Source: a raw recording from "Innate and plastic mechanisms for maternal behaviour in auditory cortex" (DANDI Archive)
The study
Mouse pups away from the nest emit ultrasonic distress calls, and virgin females can learn to retrieve them while co-housed with a mother and litter. The authors imaged calcium in excitatory or inhibitory neurons of female auditory cortex during tones, pup calls and tempo-morphed calls, to ask how much call sensitivity is innate and how pup experience and oxytocin shape it.

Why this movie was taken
It is one of many recordings made to measure neural responses to sounds, and was not chosen for what it shows. It is in vivo two-photon imaging of right auditory cortex in a co-housed, pup-experienced virgin (C57BL/6). Prototypical calls (commonest interval between syllables) and non-prototypical calls were played; sound times are not stored. One grey panel shows a calcium indicator (type not recorded) in excitatory neurons; cells brighten as calcium rises with firing. The clip covers 59.14 s, 232 frames about 0.26 s apart, from raw frames 94-327 of 1220. A 3-frame running mean (0.8 s) blurs fast changes; light smoothing, fixed contrast, gamma 0.7, enlarged 1.5-fold. Motion and bleaching are uncorrected. Scale is not recorded; the view may be rotated or mirrored.

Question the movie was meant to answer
Does the fluorescence of excitatory neurons change while pup calls are played, and if so in which cells, when and for how long?

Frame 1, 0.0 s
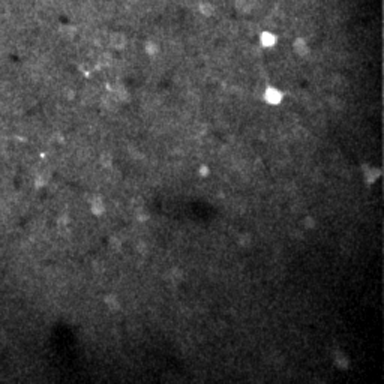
Excitatory neurons in the right auditory cortex of a pup-experienced virgin female fill this plane, each carrying an indicator that brightens when spikes open voltage-gated calcium channels. Sound normally reaches them from the cochlea through the auditory thalamus, while local inhibitory neurons, unlabelled here, limit how many fire and for how long. Other work shows that co-housing with pups, helped by oxytocin, rebalances this inhibition and sharpens cortical responses to calls. The experiment asks which cells respond to calls with common or uncommon syllable intervals, and for how long.

At this moment most of the population looks quiet: a few dozen cell bodies stand only slightly above the neuropil, the haze of fine dendrites and axons between them. Two neighbouring somata are saturated, and the lower one sends out short processes. They may be firing, but strong indicator expression or chronically high calcium would look the same, and clipping could hide further rises. Small bright points and short streaks are probably dendrites or other processes crossing the plane. The larger dark patches are probably blood vessels, or their shadows, which lack indicator and absorb light. One frame gives no baseline, and sound times are unknown, so no response can yet be assigned.

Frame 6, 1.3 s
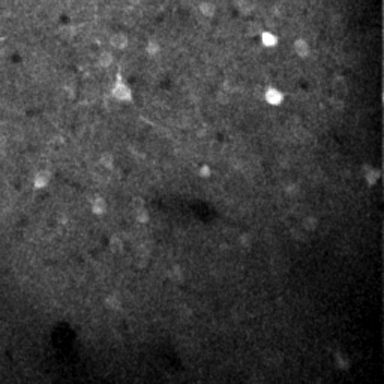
A pyramidal neuron probably fires a burst of spikes. Its soma and thick, probably apical dendrite emerge at about 1.0 s and are much brighter by 1.3 s, while a thin process running obliquely from its base lights up with them. Spikes open calcium channels in the soma and travel back into the dendrites, so joint brightening is expected. The focal plane looks steady: the vessel shadow and the quiet, ring-shaped somata keep their outlines and brightness. The rings are cell bodies whose cytoplasm holds the indicator around a darker nucleus.

Other cells are already on the way down. The two saturated neurons begin to lose their clipped area, the one nearer the central vessel faster, and the triangular soma at the field edge and another soma in a far corner also pale. They probably fired before the clip began and are now buffering and pumping out calcium. Small bright points and beaded processes fade within about 1 s, sooner than the somata, as expected of thin axons or dendrites. At 1.3 s a soma on the brighter side, far from the pyramidal cell, starts to brighten. No sound can be assigned to either rise.

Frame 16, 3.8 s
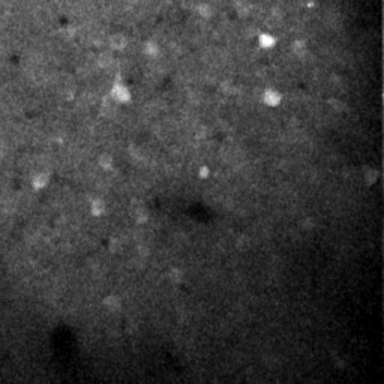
The pyramidal neuron and the bright-side soma far from it fire at nearly the same time. Both are brightest at about 1.8 s, while quiet ring-shaped somata and the vessel shadow stay fairly steady. The bright-side soma has lost half of its rise by 2.8 s, whereas the pyramidal soma drops part of the way and then holds a raised level to 3.8 s, which suits a larger calcium load or a few further spikes.

The thin process running obliquely from the base of the pyramidal cell brightens and fades with it, but faster than the soma. It is probably a basal dendrite or axon invaded by the spikes, and in other cortical pyramidal cells dendritic calcium signals also rise and decay faster than somatic ones (PMC6974354). A point beside the small round cell near the vessel shines from about 2.3 to 3.6 s, probably a separate active process.

The saturated neuron nearer the central vessel falls below clipping while its partner stays high longer, so the two are clearing calcium independently. A small movement near 3.8 s briefly dims some quiet somata by about a tenth, far less than these changes. Shared timing would suit a common input, but no sound can be assigned.

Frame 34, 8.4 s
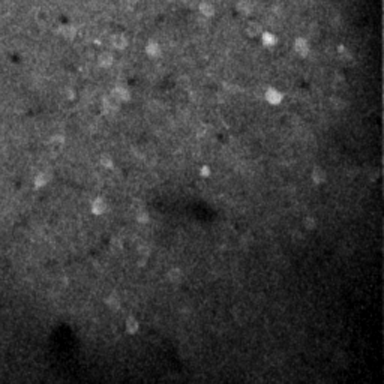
Calcium clears from the first pyramidal neuron as a second pyramidal soma touching it fires. The first cell's soma and apical dendrite pale steadily through 8.4 s. The second soma, with a short bright process at its far end, starts to rise by about 4.4 s, peaks near 5.9 s and then fades, its process leading the decline. The process belongs to this second cell, since the two rise together while the first cell is dimming.

The initially saturated neuron nearer the central vessel interrupts its own fall: it brightens again from 6.1 to 6.7 s and then resumes dimming. A renewed burst on top of calcium not yet cleared would do this. Its partner keeps fading smoothly.

Three more somata fire in turn. One near the poorly lit edge rises from about 5.6 s, one farther along the poorly lit side peaks at 7.4 s, and a ring-shaped one by a peripheral vessel rises at about 7.9 s and is bright by 8.4 s. The quiet somata and vessel shadow hold steady, so a change of depth does not explain them. Their different onsets argue against a single volley. The point beside the central vessel at 6.9 s, nearly gone by 7.7 s, is probably a briefly active process.

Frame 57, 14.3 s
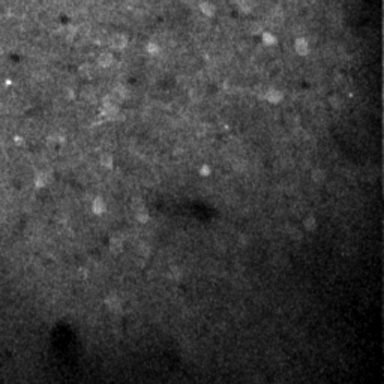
The second pyramidal neuron, the one touching the first, probably fires two more bursts. Its soma and short process rise at about 11.0 to 11.5 s, dip, and rise again by 13.6 s. The first pyramidal cell does not join in and sinks toward its resting level. The streak that crosses beside them does not follow this soma: it shines at about 9.5 to 9.7 s, is dim while the soma is bright and returns near 14 s. It is probably a process of another neuron with its own firing times.

The two initially saturated neurons continue their slow decline, the one nearer the central vessel to a broad, pale profile, as expected when calcium is pumped out with little new entry. The soma by the peripheral vessel fades by about 10.5 s after its rise at 8.4 s. Two somata on the poorly lit side that rose earlier each give a second, smaller rise near 9.2 s.

Long thin processes light up along their length, including one spanning several cell diameters at about 12 to 13.6 s, and isolated points follow at 14.3 s. These are probably axons or dendrites of neurons whose somata lie outside the plane. With quiet somata unchanged, the staggered timing argues against a population-wide response.

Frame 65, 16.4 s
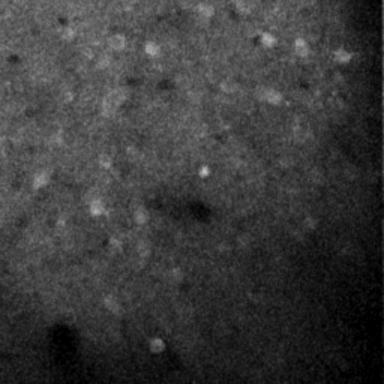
Two more neurons begin to fire at different times while the processes active just before fall quiet. A round soma by the peripheral vessel, with a darker nucleus, is faint at 15.1 s, clear from 15.6 s and still bright at 16.4 s. It lies more than a cell diameter from the ring-shaped soma seen there at 8.4 s, so it is a different neuron. A star-shaped soma with short processes, on the poorly lit side near the edge, is dim at 15.6 s and distinct at 16.1 and 16.4 s. It is probably the edge cell that rose near 6 and 9 s. Its soma and short dendrites appear together, as spike-driven calcium entry would produce.

The streak beside the two pyramidal neurons thins and is gone by about 16.1 s, and the bright points fade too, the strongest persisting longest. Thin processes hold little calcium and clear it quickly, so brief activity fits their course. With that activity over, the pyramidal pair is left as pale, hollow profiles, the resting look of cytoplasm around nuclei. The vessel shadow and the quiet somata barely change, so these events are better read as firing in separate cells than as movement of the plane.

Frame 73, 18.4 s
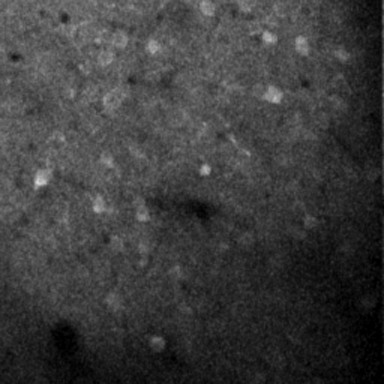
The bright-side soma, far from the central vessel, fires again, as it did at about 1.8 s. It holds a resting level until about 17.9 s, then climbs steeply at 18.2 to 18.4 s, while nearby quiet somata barely change. Frame averaging makes the onset look more gradual than the burst that probably caused it. The initially saturated neuron nearer the central vessel, now back near rest, also begins a new rise from about 17.7 s. Overlapping but staggered rises could reflect shared input or chance.

The star-shaped soma near the poorly lit edge loses its short processes by about 17.2 s and then dims in the soma, a sequence that fits dendrites clearing calcium before the cell body. The round soma by the peripheral vessel stays high to about 17.2 s and then starts to fall, so it probably fired for longer.

Processes join in separately: thin branches beside another soma show at about 17.4 to 17.7 s and then weaken, and a beaded, probably dendritic or axonal segment above the central vessel is strong near 18 s. A small sideways shift occurs in this interval, but it leaves quiet cells almost as bright as before, so it does not explain cells that brighten several tenths.

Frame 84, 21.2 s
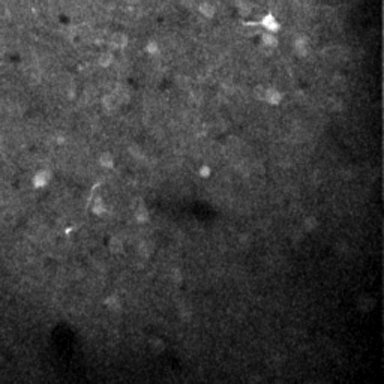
The two rising neurons fire and then clear their calcium. The bright-side soma peaks at about 18.9 s, with an ascending process, probably a dendrite, visible to about 20.5 s, and has lost half its rise by 21.0 s. The initially saturated neuron nearer the central vessel peaks at about 19.2 s and has lost half by 20.7 s. Rise in about half a second and fall over about two seconds is what spike-driven entry followed by buffering and pumping produces. Their similar timing would suit shared input. The beaded segment above the central vessel fades by 18.9 s, a separate and briefer event.

From about 20.5 s a neuron touching the other initially saturated cell fires strongly. It was a faint outline until then, and within about 0.7 s its soma and a side process, probably a dendrite, are bright enough to clip. The soma touching it does not rise with it, so the signal is specific to this cell. A curved process and a bright point elsewhere light up over the same half second and may belong to another neuron driven at that time. The round soma by the peripheral vessel keeps fading from its earlier firing, while quiet somata and the vessel shadow hold steady.

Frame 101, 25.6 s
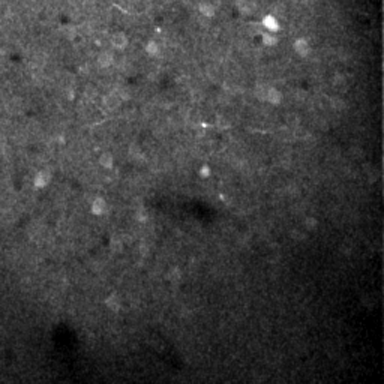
The neuron that fired at 20.5 s carries a large calcium load. Its soma stays clipped for the whole interval, but the clipped area shrinks steadily from about 22 s, so decline has probably begun beneath the ceiling. The cell was pale at 20 s, so fixed strong expression or chronically high calcium cannot explain this brightness. Prolonged firing or slow clearance of a strong burst can.

Several thin dendrites spread from it around 21.5 to 22.8 s, beyond the side process already seen. All fade while the soma stays clipped, the side process peaking at 22.3 s and falling most of the way by 24 s. Thin dendrites have more membrane per volume and clear calcium sooner, and cortical dendrites elsewhere do decay faster than somata (PMC6974354).

A soma beside the central vessel gives a short, small rise at about 23.3 s and is nearly gone a second or two later. The curved process and point that appeared with the large burst are gone by 22.8 s. From about 25 s a bright point and a long horizontal process begin to light up above the small round cell by the central vessel. Quiet somata, including that round cell, barely change, so no population-wide response is visible.

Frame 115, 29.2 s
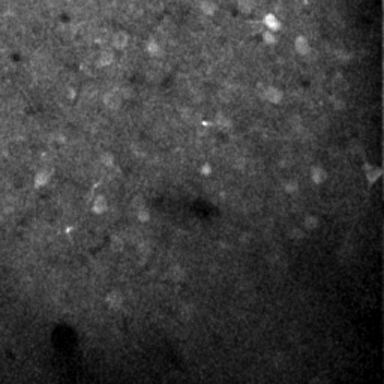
Three neurons near one another fire in overlapping bursts. A hazy soma above the small round cell rises together with a bright point and a horizontal process lying on either side of it, all peaking at about 26.6 s. The process fades first, then the soma, and the point last, as expected if all three belong to one neuron whose thinner parts differ in calcium load and clearance. A cell with short processes on the poorly lit side appears by 26.1 s, peaks at 26.6 s and loses half its rise by 28.4 s. Its rounder neighbour, which also brightened at about 7.4 s, starts at 26.6 s, peaks at 27.4 s and falls more slowly. Staggered onsets within about 1.5 s could reflect shared input, but no sound can be assigned.

The strongly active neuron with the side process drops below clipping after about 26 s and then holds a high plateau, so its calcium is falling but some firing probably continues. The curved process and bright point seen near 21 s light up again in the same places by 28.7 s, so that process is active repeatedly. From about 28.9 s the triangular soma at the field edge brightens with a process, starting its own burst. Quiet somata stay steady.

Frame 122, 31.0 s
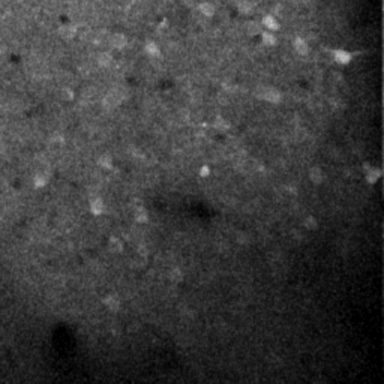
The neuron near the poorly lit edge fires strongly. It is the star-shaped cell of 16.4 s: its soma is a faint haze at 29.2 s, a modest profile by 29.7 s and bright by 30.2 s, with tapering dendrites on opposite sides, and it is near its maximum at 31.0 s. Soma and dendrites rise together, as a burst that spreads back into the dendrites would cause, and the dendrites weaken first.

The triangular soma at the field edge follows a similar course slightly earlier. It climbs from about 28.9 s to a peak at 30.0 s, when a descending process also shows, and then begins to fade. It was already bright at 0.0 s and dimmed over the following seconds, so this is probably a second burst.

The strongly active neuron with the side process holds its plateau until about 30 s and then falls more steeply to 31.0 s, probably because its firing slackens and pumps catch up. A short process elsewhere flashes around 30.2 s, and bright points from earlier activity fade. Quiet somata and the vessel shadow do not change, so the rises belong to individual cells. There is no sign of a population-wide response.

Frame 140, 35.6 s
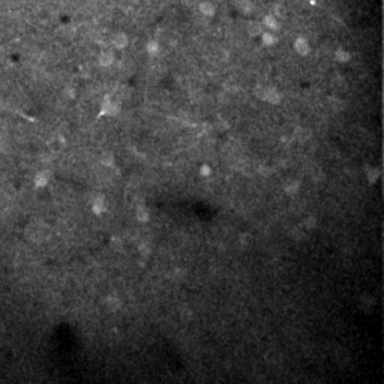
The neuron near the poorly lit edge clears its calcium after firing. Its opposed dendrites fade by about 32.5 s, while the soma dims more slowly, losing half its rise by about 34.3 s and staying in outline to 35.6 s. The ring-shaped soma beside it hardly changes, so the plane has not left the cell.

A small soma to the side of the central vessel's round cell rises from about 31 s, stays bright to about 33 s and then declines, a burst or two lasting a couple of seconds. The strongly active neuron with the side process, now one of two closely paired somata, brightens again from 32.0 to 32.5 s while its partner changes little. It had not finished clearing its earlier load, so this is a further, smaller burst of the same cell.

From about 35 s the second pyramidal neuron, with its bright basal process, begins a third episode of firing. A separate streak, a long thin process and an edge point light up over the same second. Their joint timing could mean shared input to several neurons, since quiet somata and the vessel shadow stay in place. A small movement near 34 s dims the round cell by about a tenth and explains none of these rises.

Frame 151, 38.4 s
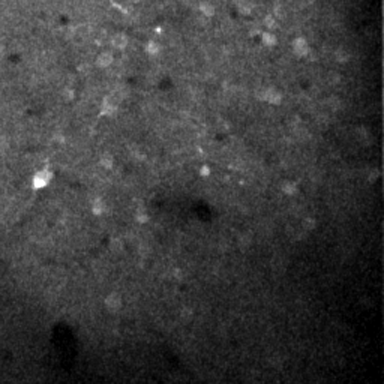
The bright-side soma, far from the central vessel, fires its strongest burst so far. It stays at a modest level through 37.4 s, climbs at 37.9 s and is partly saturated by 38.4 s, when a short ascending process, the same one that showed at about 19 s, is also bright. The nearest somata hardly change, so calcium enters this one cell, and frame averaging stretches the onset. This is its third large rise, after 1.8 and 18.9 s.

The second pyramidal neuron, with its basal process, peaks at 36.1 s and loses half its rise by about 37.6 s. The separate streak beside it fades faster, as thin processes have done throughout. The triangular soma at the field edge keeps paling slowly from its burst at 30 s. The short-process cell on the poorly lit side gives a small rise near 36 s.

A bright point and a streak grow elsewhere from about 37 s, and fine processes light up beside the round cell by the vessel at 38.4 s, probably axons or dendrites of neurons outside the plane. A slight movement near 37.4 s dims quiet cells by about 5 percent and then passes, too little and in the wrong direction to produce these rises. No population-wide response appears.

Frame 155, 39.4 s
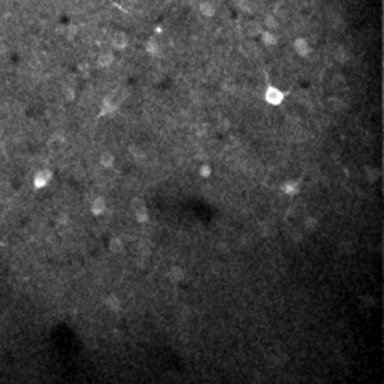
The initially saturated neuron nearer the central vessel, on the poorly lit side, fires a strong new burst. Its soma is a pale, broad profile until 38.7 s and a clear outline by 38.9 s. It then brightens in place to a ring at 39.2 s and saturates around a dimmer centre by 39.4 s. The indicator fills the cytoplasm and is sparse in the nucleus, so the ring marks calcium rising around it. An ascending process and a shorter side process, probably dendrites, brighten with the soma. A second neuron, the short-process cell that fired near 26.6 s, brightens over the same half second and again shows its fine processes. Shared input could explain the timing, but no sound can be assigned.

The focal plane is at its steadiest here: quiet somata, the round cell by the vessel and the vessel shadow keep their place and brightness. The rise from pale to saturated in under a second is therefore calcium entry. The bright-side soma, saturated at 38.4 s, is already dimming as its ascending process weakens, consistent with early clearance. Fine processes and points near the round cell fade, so their activity was brief. Most other somata stay steady.

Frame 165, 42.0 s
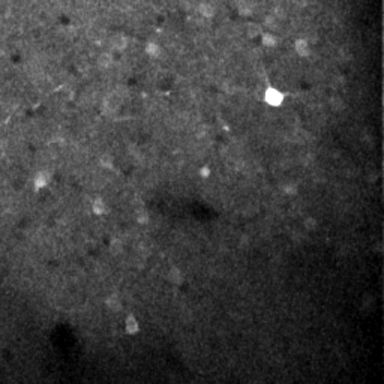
The strongly active neuron on the poorly lit side keeps firing or is still clearing a large calcium load. Its cytoplasmic ring fills to a fully saturated soma by 39.9 s, while its ascending process, probably the apical dendrite, lights up along a longer stretch and peaks at about 40.4 s. From about 41.2 s the dendrite pales while the soma remains clipped, and the round cell by the central vessel stays steady. Thin dendrites can clear calcium faster than somata because they have more membrane per volume, and slower somatic than dendritic kinetics are seen in other cortical pyramidal cells (PMC6974354).

The short-process neuron peaks around 39.9 s, with a side process showing, and has lost half its rise by about 41.0 s, fading to a faint profile by 42.0 s. Its shorter signal suits a smaller burst, and the overlapping rise still allows shared input.

Two bright points, probably processes, flash at 40.7 to 41.2 s and fade by 42.0 s. The triangular, ring-like soma by the peripheral vessel, the cell that rose at 8.4 s, then brightens sharply between 41.5 and 42.0 s, and several thin streaks elsewhere light up with it. These are probably a new burst and separate active processes.

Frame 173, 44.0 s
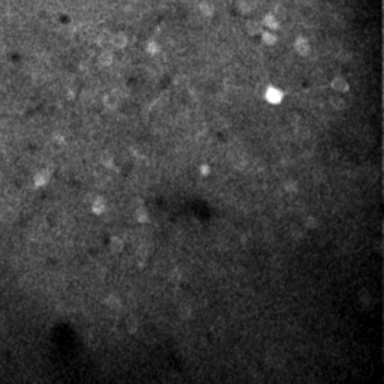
The strongly active neuron on the poorly lit side still holds a high calcium load. Its soma remains clipped, but the clipped area keeps shrinking, so its calcium is probably declining below the display ceiling. Its ascending dendrite shrinks to a stub by 43.0 s and is gone by 43.8 s, while the soma and the quiet cells around it keep their outlines. That order, dendrite first and soma last, fits faster clearance from thin processes.

The triangular soma by the peripheral vessel loses half its rise by about 43.0 s, a fast rise and fall that fits one short burst. The streaks and points that lit up with it fade over a similar period.

The neuron with the side process, one of the closely paired somata, fires again: it brightens from 42.8 s, peaks at about 43.3 s and stays raised to 44.0 s, while its partner changes little. It also rose at 20.5 and 32.0 s. A ring-shaped soma near the poorly lit edge appears at 43.8 to 44.0 s, its bright rim marking calcium in the cytoplasm, as a thin curved process lights up elsewhere. The vessel shadow and quiet somata are unchanged. No population-wide response appears.

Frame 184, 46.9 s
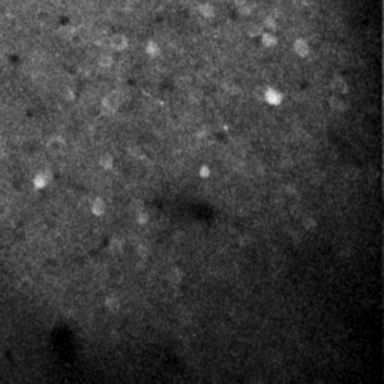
The strongly active neuron on the poorly lit side is probably clearing its long calcium load at last, as firing slows and pumps and buffers catch up. Its soma is still partly clipped at 45.1 s, then falls below clipping to 46.9 s while keeping its outline, and the round cell by the vessel holds steady. The ring-shaped soma at the poorly lit edge peaks at about 44.3 s and fades within a second or two, its own brief event.

The bright-side soma, far from the vessel, fires again: it jumps between 44.5 and 45.1 s, peaks at about 45.3 s and has lost half its rise by about 46.1 s. This is its fourth such rise, after 1.8, 18.9 and 38.4 s, each in the same place and with a fast onset, so it is the most regularly re-activated neuron here. A bright point above the vessel follows almost the same course, peaking at 45.8 s, and a horizontal streak shows briefly at 45.6 to 45.8 s. Both are probably active axons or dendrites.

The more active of the closely paired somata loses most of its rise by 46.9 s as its partner persists, compatible with a small burst ending. No population-wide response appears.

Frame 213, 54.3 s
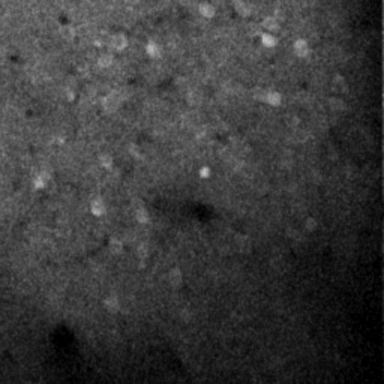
The strongly active neuron on the poorly lit side continues to clear its calcium, dimming from 46.9 s to a pale soma beside a hazy profile by 54.3 s. The bright-side soma also fades to rest. The round cell by the vessel and other quiet somata stay steady, which argues against general bleaching or loss of focus. The active neuron's long tail outlasts the few seconds that single bursts take in other cells here, so firing probably tapers off gradually, or a heavily loaded cell clears slowly.

The other initially saturated neuron, farther from the central vessel and at rest since about 16 s, fires a new burst. Its soma is modest through 50.7 s, rises at 50.9 s and peaks at 51.5 s. Half of the rise is gone by about 52.2 s, and a small excess remains at 54.3 s, while its nearest neighbours change little.

Thin processes light up in two waves just before. A curved process and bright point are active at about 48.5 to 49.9 s, and other branched streaks and points at about 49.7 to 51 s. They lie in different places and last about a second or two each, as axons or dendrites of out-of-plane neurons would. No population-wide rise of somata follows.

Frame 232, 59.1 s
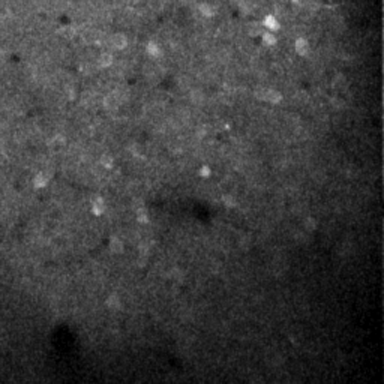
The neuron with the side process, far from the central vessel, fires another strong burst. It is the cell that saturated at 21 s. Its soma is a faint haze at 54.0 s, rises from about 54.5 s and saturates by 55.0 s, with the side process, probably a dendrite, bright again. It stays clipped to about 56 s, then dims, the process leading and nearly gone by 57.9 s. After a low near 58.1 s the soma brightens slightly to 59.1 s, perhaps from a few more spikes. This fast rise and slower fall fits calcium entry and clearance, and the soma touching it only continues to dim slightly.

A soma beside the central vessel, weakly active at about 23.3 s, rises at about 56.6 s, peaks near 57.1 s and fades to 59.1 s, probably a small burst. Oblique processes on the bright side light up at about 57.6 s and fade within about a second, probably axons or dendrites active on their own. The neuron that saturated at 39.4 s keeps paling toward rest.

Most somata change little, and quiet cells and vessels hold their place. The clip therefore shows sparse, staggered activity in single cells, often repeated in the same ones, but without sound times none can be tied to calls.

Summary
Excitatory neurons of auditory cortex receive sound input through the thalamus, and in other work local inhibition limits how many fire. Spikes admit calcium, which brightens the indicator; buffering and pumping then dim it. Here activity is sparse, staggered and repeated. About seventeen somata give a clear rise, mostly within half a second to a second, then fall over one to several seconds. Two neighbours start saturated and fade by about 16 s. The one nearer the central vessel rises again at 6.1 and 17.7 s, saturates from 39.4 s to about 45 s and pales by 54 s; the other fires again at 50.9 s. A neuron touching the latter fires at 20.5, 32.0, 42.8 and 54.5 s. The bright-side soma fires near 1.3, 18.4, 37.9 and 44.8 s. Two adjoining pyramidal neurons fire separately: one at 1 s, the other near 5, 11 and 35 s.

Dendrites and axons also flash, usually more briefly than somata. The focal plane is nearly steady: quiet somata together vary by only about 5 percent, and vessels and resting cells keep their outlines. Depth change therefore does not explain the bursts. In another recording of this same field, the same neurons rise and return to rest at other times, so fixed high expression is unlikely.

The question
Partly. Fluorescence clearly changes in a minority of excitatory neurons, but the movie cannot show that calls caused it, because sound times are not stored. The best cases are the initially bright neuron nearer the central vessel (39.2 to 54.3 s, clipped for five to six seconds), the neuron touching its partner (clipped about 21 to 26 s, and again from 55.0 to 56.1 s) and the bright-side soma (four rises, each half gone in about one to three seconds). Most other rises are half gone in one to three seconds. Clipping and averaging make onsets and durations approximate. No population-wide rise appears. Pooled over cells and processes, rises are no more bunched than chance and show no regular repeat. That test would usually catch about a third of rises locked to an evenly repeated sound, but not weaker or irregular locking. Common and uncommon call intervals cannot be compared.

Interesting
1. A few neurons fire again and again while most stay quiet. In awake rat auditory cortex sounds strongly drive under 5 percent of cells at any instant (PMC2214813), and in trained mice a sparse set answers a learned sound with prolonged bursts (PMC7459331). These repeaters could be such cells for calls, or simply excitable ones. Confidence in the repetition is high, in any link to calls low. Aligning many repeats to sounds, with nearby inhibitory cells also imaged, would test this.

2. The neuron that saturates at 39.4 s holds high calcium for many seconds, then dims slowly. This could mean prolonged firing, slow clearance or a heavily loaded cell. It had returned to rest beforehand, which makes a permanently overloaded cell less likely. I am fairly confident the signal is sustained, but not why. Unclipped imaging with targeted electrical recording would separate these.

3. Dendrites of the strongest neurons light up with the soma but fade seconds earlier, while other processes flash with no active soma in view. Faster dendritic clearance fits other cortical work (PMC6974354), and the isolated flashes probably belong to neurons above or below the plane. I am fairly confident of the order, less so of the origin. Imaging several depths at once, with a calcium-insensitive label, would trace each process to its cell.

